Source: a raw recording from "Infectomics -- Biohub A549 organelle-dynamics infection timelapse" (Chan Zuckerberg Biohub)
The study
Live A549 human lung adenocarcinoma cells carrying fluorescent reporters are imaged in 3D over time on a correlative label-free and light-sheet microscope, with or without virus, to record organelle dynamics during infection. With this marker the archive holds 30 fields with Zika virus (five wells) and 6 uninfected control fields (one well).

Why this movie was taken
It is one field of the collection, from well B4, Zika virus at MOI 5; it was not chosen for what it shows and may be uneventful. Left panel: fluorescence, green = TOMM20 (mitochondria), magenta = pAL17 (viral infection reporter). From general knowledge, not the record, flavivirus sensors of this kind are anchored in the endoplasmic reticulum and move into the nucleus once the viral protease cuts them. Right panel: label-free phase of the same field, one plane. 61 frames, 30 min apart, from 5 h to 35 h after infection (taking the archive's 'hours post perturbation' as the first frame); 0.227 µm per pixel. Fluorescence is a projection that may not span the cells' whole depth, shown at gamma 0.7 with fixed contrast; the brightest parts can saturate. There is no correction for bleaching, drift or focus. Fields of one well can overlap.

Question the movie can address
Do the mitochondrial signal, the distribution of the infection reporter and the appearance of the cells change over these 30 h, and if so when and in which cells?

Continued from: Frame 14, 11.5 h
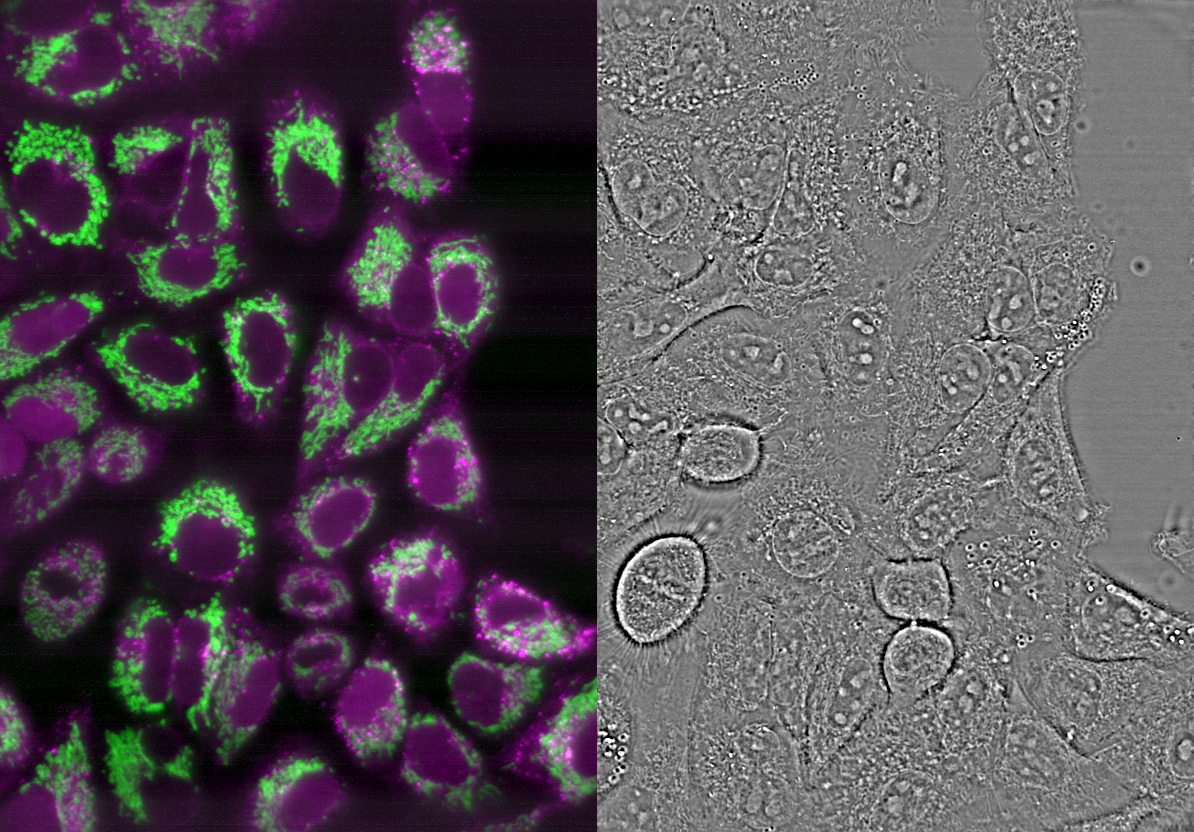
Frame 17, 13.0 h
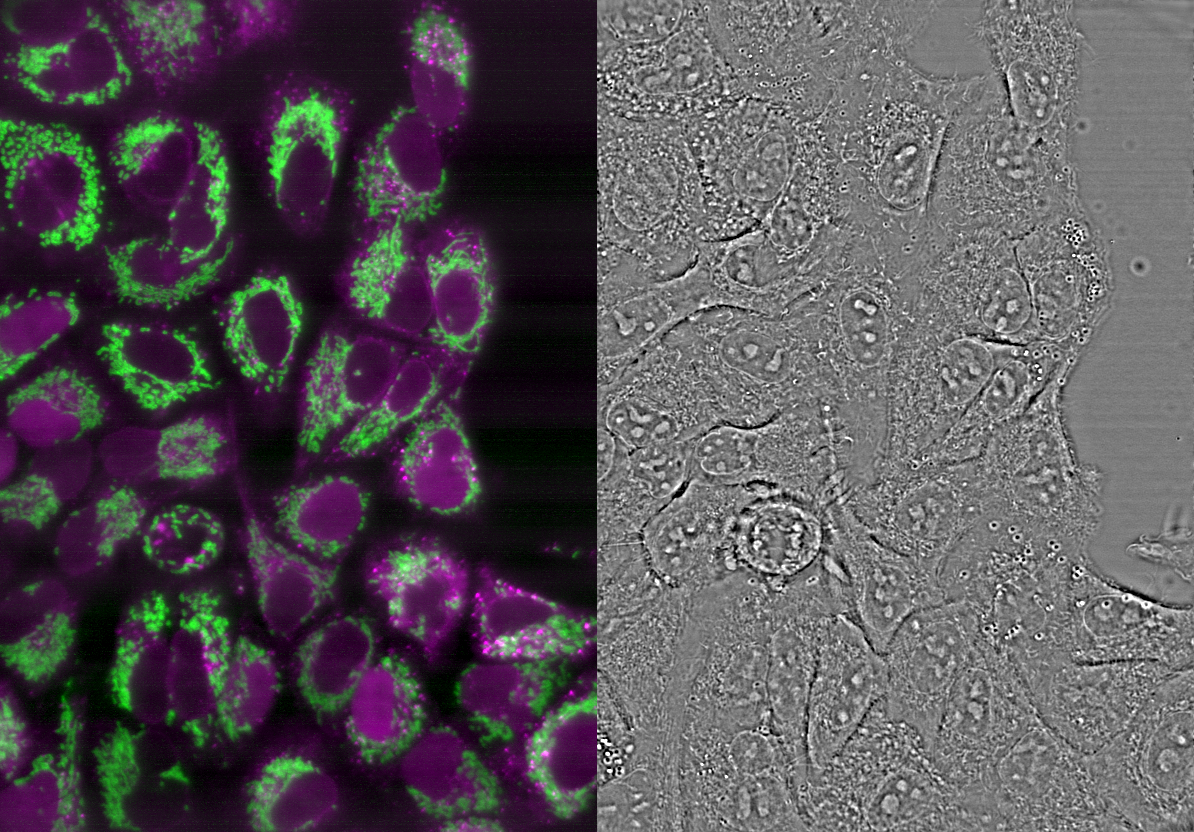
Reporter is now gathering in a few nuclei, as expected if NS2B-NS3 has begun to cut it, while the sheet keeps cycling. The oval lower-sheet nucleus is about 75% brighter than at 9 h and roughly twice as bright as its own cytoplasm. The left-edge nucleus has a similar ratio, and about one nucleus in seven now clearly exceeds its cytoplasm, which uninfected fields of this experiment don't show. In other work, a comparable reporter began moving into nuclei about 8 h after dengue infection [PMC9640912], so the timing is plausible. The nucleus just above the triangular daughter also exceeds its cytoplasm, though it re-formed only two hours ago.

The rounded cell at lower left had divided by 12.0 h, and its daughters have flattened with most of their mitochondria on the sides facing apart. The central daughters have respread; one is triangular with a long, thin process.

The bright-TOMM20 cell between these groups contracted by 12.0 h, lost its smooth nuclear pAL17 and let puncta into the central area. It is still an undivided, granular sphere at 13.0 h with no clear plate, slower than earlier mitoses. An end-on spindle, ordinary variation or stress could explain that; one cell doesn't implicate virus.

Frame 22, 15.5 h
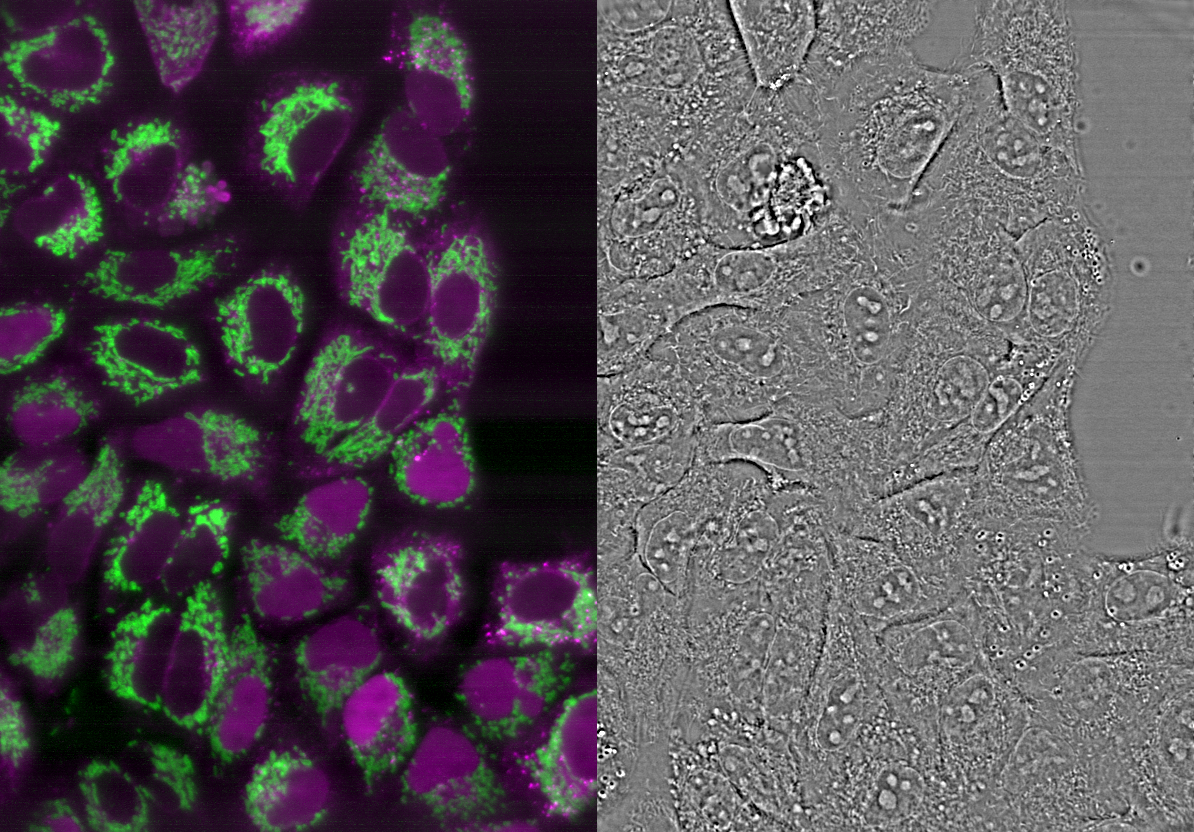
Probable viral protease activity is spreading through the lower sheet: about a quarter of nuclei now hold clearly more pAL17 than their cytoplasm. The oval nucleus is 2.5 times as bright as at 9 h. The margin cell's nucleus and both daughters of the lower-sheet sphere are also well above their cytoplasm, and the nucleus flagged at 13.0 h has risen further. Some of these cells divided at about 11 h, but reimport alone should not keep rising for hours, and other post-mitotic cells stay below their cytoplasm. Uninfected fields show no such nuclei, so cleavage is the best explanation.

One cell in the upper left, wedged between two neighbours, has probably begun to die, the first likely death in this field. At 15.0 h it was flat, with its mitochondria in a long strip. Thirty minutes later it is a blebbing, strongly refractile clump with short TOMM20 fragments and a bright pAL17 mass at one side. That suggests apoptosis, though an abnormal mitosis isn't excluded. With no nuclear rise beforehand, nothing links this death to Zika.

Division continues. The slow sphere had split by 13.5 h; an upper-left cell rounded at 13.5 h and divided by 14.0 h, and a lower-left one did so at 14.5 and 15.0 h.

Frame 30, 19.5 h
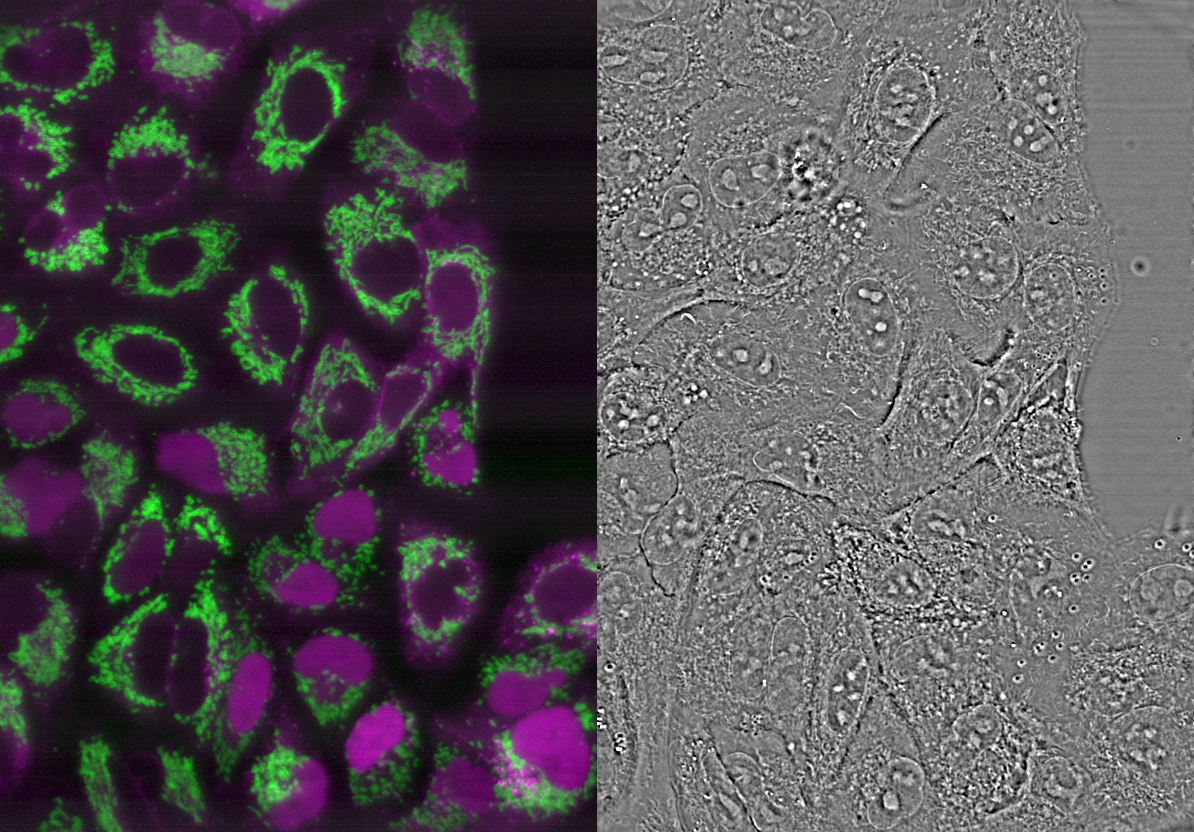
Viral protease has probably now moved most of the reporter into the nucleus in many lower-sheet cells, and the field has split into two patterns. In these cells and in the crescent-shaped cell left of centre, the nucleus is two to six times brighter than the cytoplasm, which has largely emptied. That is what releasing an ER-anchored reporter should do, and unequal expression alone wouldn't reverse the nucleus-to-cytoplasm balance. The oval lower-sheet nucleus is brightest, closely followed by a large one at lower right, which has gained about 70% since 15.5 h. Most upper and margin cells keep the opposite pattern, with dark nuclei, a bright nuclear rim and reticular cytoplasm, so their reporter still looks intact in the ER.

From about 18 h, one lower-central cell contracts, its border coarsens and its compact nucleus brightens, with short, sparse mitochondria around it. Contraction could itself concentrate reporter. The margin cell's bright nucleus is deeply indented, among punctate mitochondria. Dim-nucleus neighbours keep tubular networks.

The blebbing cell did die: its blebs lost almost all fluorescence by 17.0 h, and its remnant has broken into fragments, supporting apoptosis. A top-edge cell rounded at 16.0 h, probably in mitosis, and has respread.

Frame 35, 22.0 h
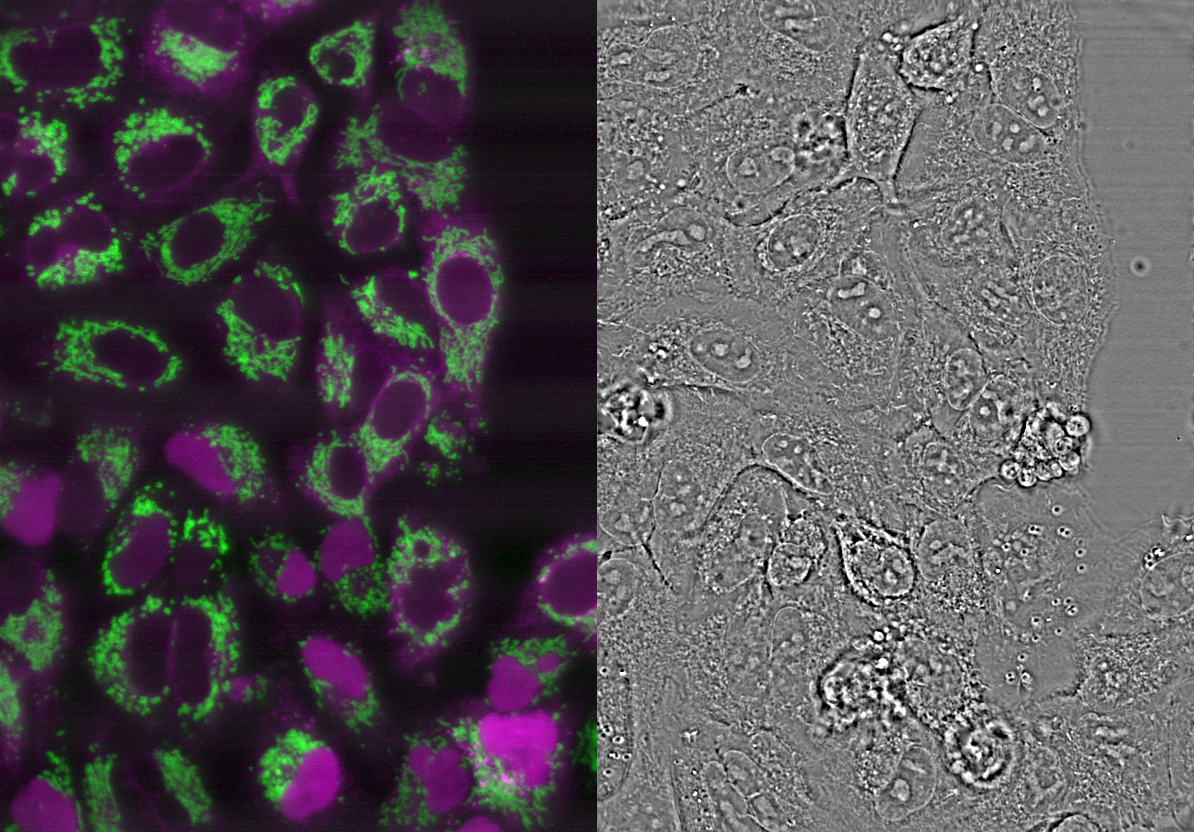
Death is now striking cells whose reporter entered the nucleus early, which strengthens the link to infection. Four collapse into blebbing, refractile clumps: by 20.0 h a left-edge cell and the lower-central cell with the oval, brightest nucleus, then by 22.0 h the margin cell with the indented nucleus and a lower cell with an elongated one. The first two were also the first to show nuclear reporter, at about 11-12.5 h, and all four die roughly 8-9 h after theirs clearly exceeded the cytoplasm. Each loses its smooth nuclear signal within one 30 min interval, leaving mitochondrial fragments or faint remnants. This fits apoptosis followed by reporter leakage, though collapsed cells may also leave the projected depth. Views of three uninfected fields, all from one well, show no comparable run of collapses, so Zika-induced death is probable.

Three dim-nucleus cells meanwhile divide, in the centre by 21.0 h and in the upper sheet by 21.0 and 21.5 h, and their daughters rebuild mitochondrial networks. Virus exposure therefore hasn't stopped cycling across the sheet.

The cell contracting since 18 h survives with a smaller nucleus and sparse mitochondria. The large lower-right nucleus, now the brightest, also persists; it brightened later, so time since cleavage began may matter more than brightness.

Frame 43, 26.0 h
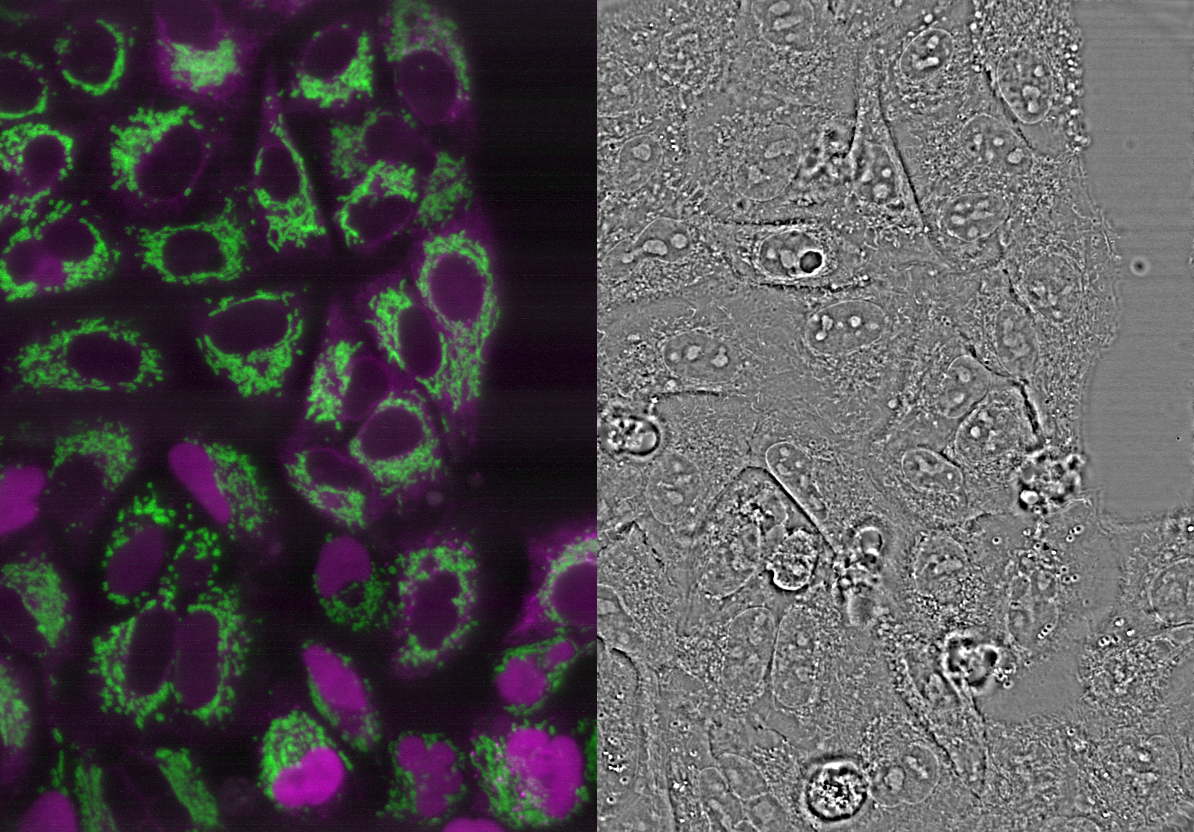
Death continues among cells with raised nuclear pAL17, but slowly and unevenly. The lower-central cell that had been contracting since 18 h holds its small bright nucleus through 24.0 h, then by 24.5 h has collapsed into a blebbing clump and lost its fluorescence. A shrinkage of six hours ending in abrupt collapse suggests prolonged stress, then an apoptosis-like end, plausibly driven by virus. Earlier corpses have condensed into refractile, non-fluorescent bodies.

Other bright-nucleus cells survive, including the crescent-shaped one and the lower-right one, whose nucleus now looks lobed.

Just below the crescent-shaped cell, the two daughters of the slow sphere are stressed despite faint reporter. One has been rounded since about 23 h, with sparse, beaded mitochondria. Their nuclei are dim in absolute terms but hold about 1.5 and 2 times the signal of their emptied cytoplasm, so they fit cleavage in low-expressing cells; brightness alone would miss them.

In the upper sheet, another cell acquires a dense vacuole or inclusion over its nucleus by 25.5 h, though its mitochondrial ring is intact. Most upper cells keep tubular networks with reporter outside the nucleus, and a large upper-left cell rounded at 25.0 h and divided by 25.5 h, so uncleaved cells still cycle.

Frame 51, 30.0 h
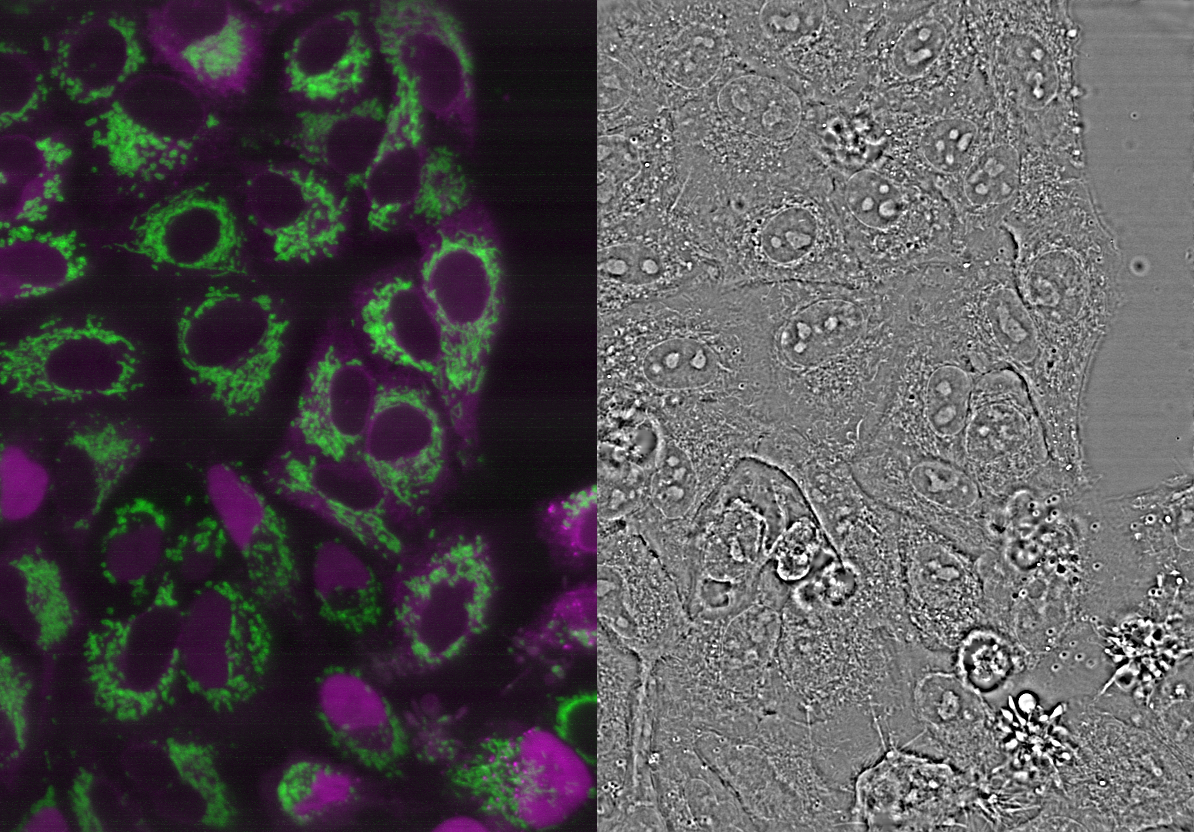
Death keeps claiming cells with raised nuclear pAL17, in keeping with virus-driven killing. Two at the lower right, probably sisters from the 11 h division, still had lobed or split reporter-filled nuclei in spread cells at 26.5 h. By 27.0 h both are blebbing clumps; one keeps a smooth nuclear signal and the other a weaker patch, and by 27.5 h both signals are gone. Blebbing therefore came before full leakage, as in apoptosis followed by membrane failure. By 30.0 h their remains are spiky.

A third, next to them, is contracting: its border has coarsened and its nuclear signal has shrunk and dimmed, so it may follow. The crescent-shaped cell and the brightest lower-right one survive.

New conversion is still occurring. The twin lower daughters from 7.5 h had matching dark nuclei until about 22 h; since then one nucleus has filled and now exceeds its cytoplasm, while its sister stays dark with a clear rim, so sisters can differ in infection or its timing.

The puncta-rich right-edge cell, its reporter still outside the nucleus, rounded at 27.0 h and had divided by 27.5 h. The upper-sheet inclusion was gone by about 28 h with the cell healthy, so it was probably transient or overlying debris.

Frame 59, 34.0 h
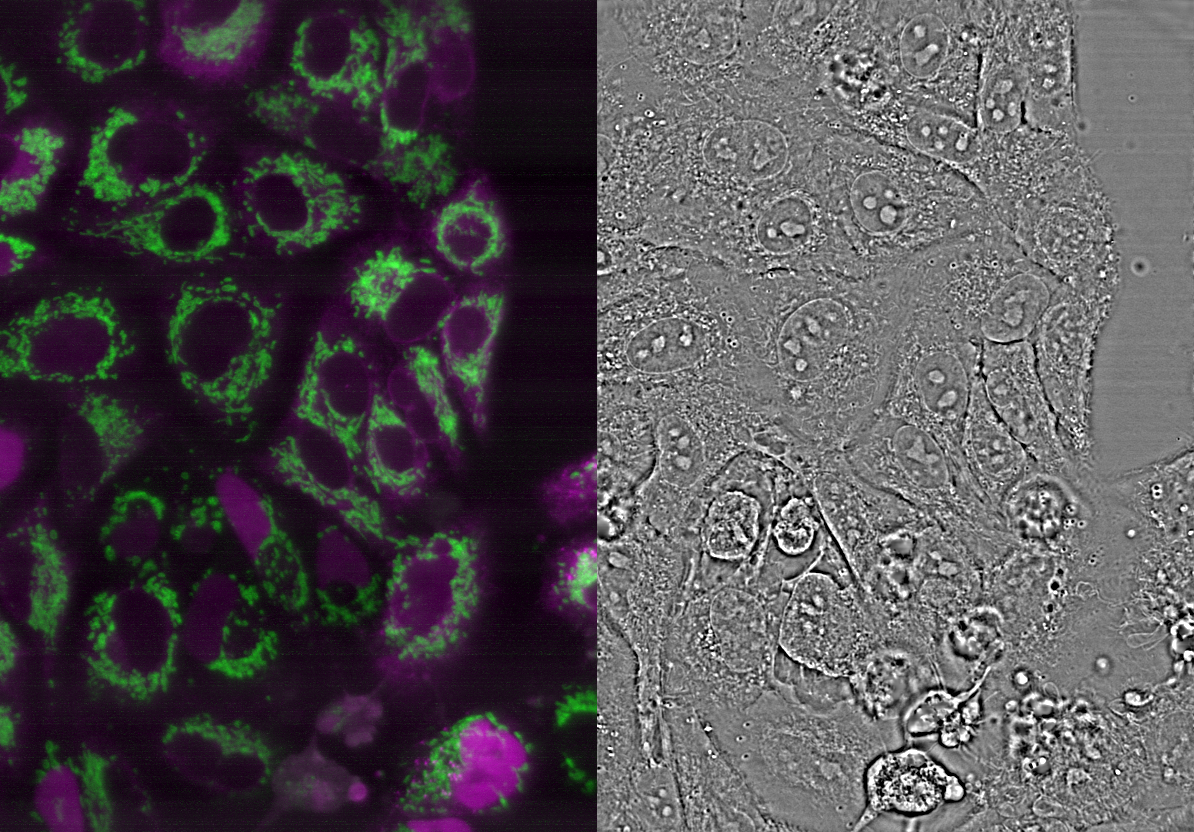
Infected-looking cells are still dying while others at the sheet's edges keep dividing. The lower-sheet cell flagged at 30.0 h did collapse, by 31.5 h, but its neighbour, which still had a smooth, bright pAL17 nucleus at 30.0 h, went first, losing that signal by 30.5 h. Both became blebbing clumps and are now shrunken remains with faint, diffuse fluorescence, consistent with apoptosis followed by reporter leakage. Advance contraction is therefore not always visible.

Near the margin, two cells whose reporter still lay outside the nucleus divided, one by 31.5 h and the outermost by 33.5 h, and a left-edge cell rounded at 31.0 h and had divided by 31.5 h. Both margin pairs have re-formed nuclei ringed by mitochondria, so cycling persists more than 30 h after virus was added; whether these cells are uninfected or only below the reporter's threshold is unknown.

The crescent-shaped cell survives, as does the brightest lower-right one, though its nucleus is now uneven. In the lower sheet, the twin whose nucleus filled from about 22 h has drawn in its border and gathered its mitochondria to one side, perhaps early stress following cleavage.

